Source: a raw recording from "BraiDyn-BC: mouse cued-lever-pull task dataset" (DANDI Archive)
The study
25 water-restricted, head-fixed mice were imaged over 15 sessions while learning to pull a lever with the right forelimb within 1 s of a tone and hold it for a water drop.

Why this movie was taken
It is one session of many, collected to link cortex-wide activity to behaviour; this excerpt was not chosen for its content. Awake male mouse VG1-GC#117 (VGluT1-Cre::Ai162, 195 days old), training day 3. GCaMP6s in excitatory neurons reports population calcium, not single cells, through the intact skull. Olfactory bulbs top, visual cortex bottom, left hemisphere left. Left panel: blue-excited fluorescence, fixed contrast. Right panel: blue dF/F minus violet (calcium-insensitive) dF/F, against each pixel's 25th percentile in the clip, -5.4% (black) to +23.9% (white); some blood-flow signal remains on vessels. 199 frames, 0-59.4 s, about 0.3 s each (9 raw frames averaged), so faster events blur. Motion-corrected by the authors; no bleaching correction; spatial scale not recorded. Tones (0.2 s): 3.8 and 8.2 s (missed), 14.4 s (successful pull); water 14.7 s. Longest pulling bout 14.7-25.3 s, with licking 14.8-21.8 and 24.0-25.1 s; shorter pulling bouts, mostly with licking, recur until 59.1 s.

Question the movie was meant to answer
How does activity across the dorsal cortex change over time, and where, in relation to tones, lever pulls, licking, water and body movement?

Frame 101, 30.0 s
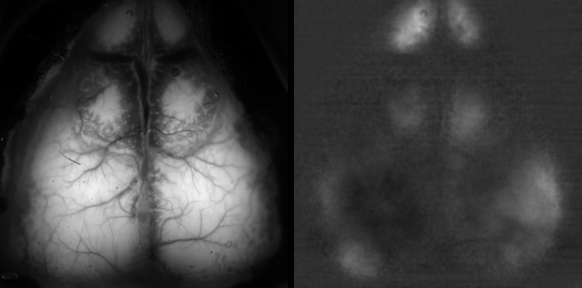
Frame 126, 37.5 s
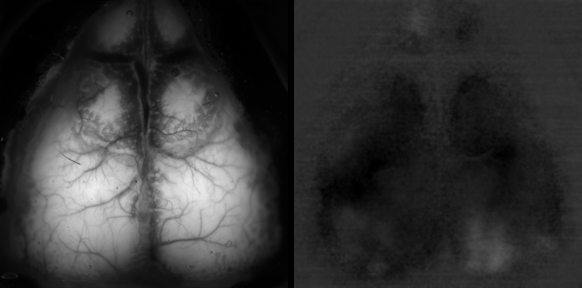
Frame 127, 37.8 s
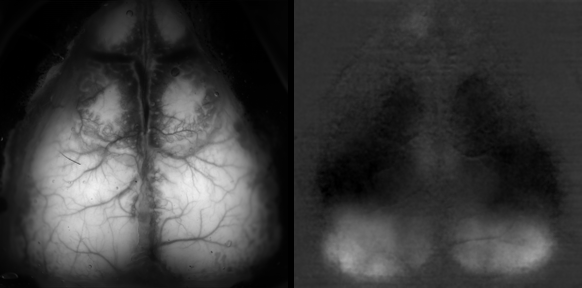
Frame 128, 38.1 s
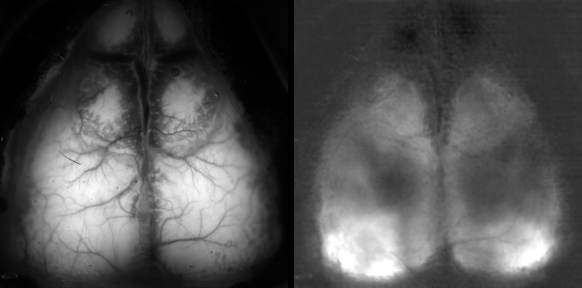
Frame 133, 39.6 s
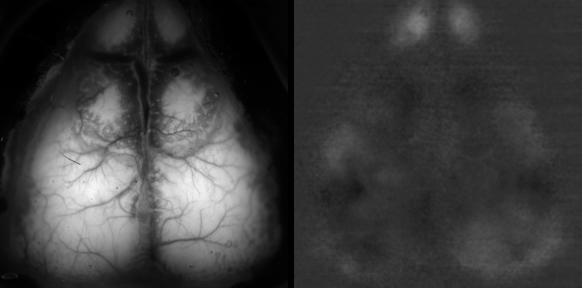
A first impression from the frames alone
The olfactory bulbs are in a trough at the start of nearly every later pull-and-lick bout, and recover after it. Seen: the bulbs are dim or below reference, often more so on the right, close to pull onset at 27.5, 31.7, 35.5, 38.2, 41.8, 45.8, 49.0, 53.8 and 57.7 s (frames near 27.6, 32.1, 35.4, 38.1, 42.3, 45.6, 49.2, 53.7-54.3 and 57.6 s). They are bright again after several bouts (30.0, 39.6, 47.4, 52.5 s). They are also bright in mid-licking at 16.8-21.9 s, so licking itself does not lower them, and the left bulb is already recovering at the lick-free pull at 50.4 s. The earlier notes treat the bulb as varying partly independently; this looks like a fixed phase relation, with the bulb still low while cortex is already rising. Inference: respiration may be reorganised, with a pause or reduced sniffing before a licking attempt and sniffing afterwards, or top-down inhibition may act on the bulb. Established: bulb output is strongly paced by nasal airflow. The lick bout at 24.0 s, when the left bulb was fairly bright, is an exception. Motion or blood volume could contribute.

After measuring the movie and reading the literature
Smell-centre activity rises late, after each lick attempt
In three mice pulling a lever and licking for water, activity in the olfactory bulbs was usually low when an attempt began and rose about a second after frontal cortex in 50 of 54 attempts; changes in sniffing are a likely but untested cause.

What could not be tested comes first: breathing, pupil and the violet channel were not available, so the cause is open, and blood volume is only indirectly limited.

The first reader saw the olfactory bulbs dark at the start of later pull-and-lick attempts and bright afterwards. The pixels agree. In the main movie the bulbs average -0.86 z at onset and rise in 8 of 8 measurable bouts (frames). One of nine onsets (27.5 s) is not low, and several are low rather than minimal.

It repeats in four of five other clips: two of this mouse and one from each of two others, 46 of 48 bouts rising. A fourth mouse with a dim bulb does not show it (trough p=0.63; 0.14 at lick onsets). The bulb's half-rise follows frontal cortex in 50 of 54 bouts, by about 0.7-1.1 s, and trough and rise survive removal of estimated motion in all five positive movies, although motion correlates strongly with the bulb in two and halves the rise in the main one.

Could processing make this? The 25th-percentile reference sets the zero, so 'below reference' has no absolute meaning, but it does not alter timing. Black clipping affects up to 49% of right-bulb pixels in the worst main frame and up to 85% in 16130724; it would flatten troughs, not create them, and the blue panel agrees. Averaging nine frames (0.3 s) and slow GCaMP6s blur onsets but apply to both regions. Clips of 59 s are short, and starting at 26 s in the main movie follows the first reader's choice.

Why is the bulb low at onset? Mostly, I think, because a transient after the previous bout has decayed: within movies, shorter gaps go with steeper falls into the next onset (rho 0.39, p=0.004). This does not exclude a separate pre-bout dip. The bulb is falling into 40 of 54 onsets, pre-onset terms improve the fit in three movies, and the five long gaps, four from one session, have mixed slopes. At matched time since the last bout the bulb is also lower before an attempt in 75% of 48 sets, unlike three cortical regions, but not in 16130778 and not significantly without two movies of the main mouse.

Sniffing is a plausible driver, since odour-free sniff bursts change bulb calcium in awake mice (PMC3610170). Arousal is a serious rival: the source paper says bulb traces match pupil dilation around pulls in one session, which already contains part of this result. New here are the low onset, the lag and their repetition. Session-wide violet and blue traces, pupil, nose video and airflow would decide.

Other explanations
1. Pause in sniffing or inhibition before a bout (first reader), about 25%. For: at matched time since the last bout ended, the bulb is 0.51 z lower 0.6 s before an attempt than in still-waiting gaps (75% of 48 sets, p=0.001); frontal, somatosensory and visual ROIs show no such difference (p 0.34-0.36). Against: positive in sign only in 4 of 5 movies (16130778: +0.05), and p=0.13 without main and 16130733. A sniffing epoch that ends before the next attempt fits equally.
2. Arousal/neuromodulation without sniffing, about 25% as driver: the source paper says bulb traces follow pupil dilation in its example session. Not tested here.
3. Motion, about 5% as whole cause. Vertical shift correlates with the bulb at 0.68 (main) and 0.81 (16130857), and regression cuts the main rise from 4.80 to 2.57%; yet the effect survives regression in all five.
4. Blood volume, about 7%. Blue alone shows the same effect, but blue is itself blood-sensitive; the blue-minus-corrected residual rises 0.1-1.6% against 4-7%. The decisive violet trace was unavailable.
5. Mere rhythm: onsets recur every 3.7-5 s, but circular shifts keep that rhythm and still reject chance.

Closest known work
Nearest: PMC12307678 (opened, passages): same dataset; OB follows pupil around pulls in one session. Left as new: the low onset, the 0.7-1.1 s lag behind frontal cortex, the gap dependence, and repetition in 5 of 6 clips.
PMC3610170 (opened, passages): in awake mice sniff bursts change whole-bulb mitral/tufted calcium without odour. Same possible mechanism; no lever or lick bouts.
PMC6030445 (opened, passages): sniff changes correlate with anticipatory licking in an odour task; whole-cell recordings.
PMC4080262 (opened, passages): feedback axons in the bulb respond to odour-free sniff bursts; different signal source.
PMC9671502 (opened, passages): widefield cortex predicts self-initiated pulls; bulb only an alignment landmark in what I read.
PMC7378796, PMC4053074 (abstract openings only): bulb activity follows respiration.

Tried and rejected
Against my reading: (a) bulb falling into onset in 40 of 54 bouts, and long-gap slopes mixed, so my first statement that the bulb is flat at its floor in long gaps was an average of five and is withdrawn. (b) Of 4 bouts with gaps under 2 s with measurable slopes, signs are mixed. (c) Gap-slope rho is weak in 16130724 (0.11) and 16130733 (0.21). (d) Pre-onset terms raise cross-validated R2 in main, 16130724, 16130733 (0.05/0.18/0.00 to 0.19/0.35/0.30); overall bout timing explains little. (e) 10 of 56 bulb peaks fall outside 0.3-3 s after a bout onset, 6 of them in 16130857; some lie in long bouts, so I no longer call them lick-free. (f) In 16131003 the blue average dips at 5 lick onsets but not at 3 lick-free pulls; a separate test over 6 lick onsets gave dip p=0.35, only 2 of 6 clear dips. (g) Lack of dependence on bout length (rho 0.15, p=0.29) is absence of evidence.
Background beside the bulb is flat (0.00-0.05%). Tests were many and uncorrected; bouts cluster in few mice.

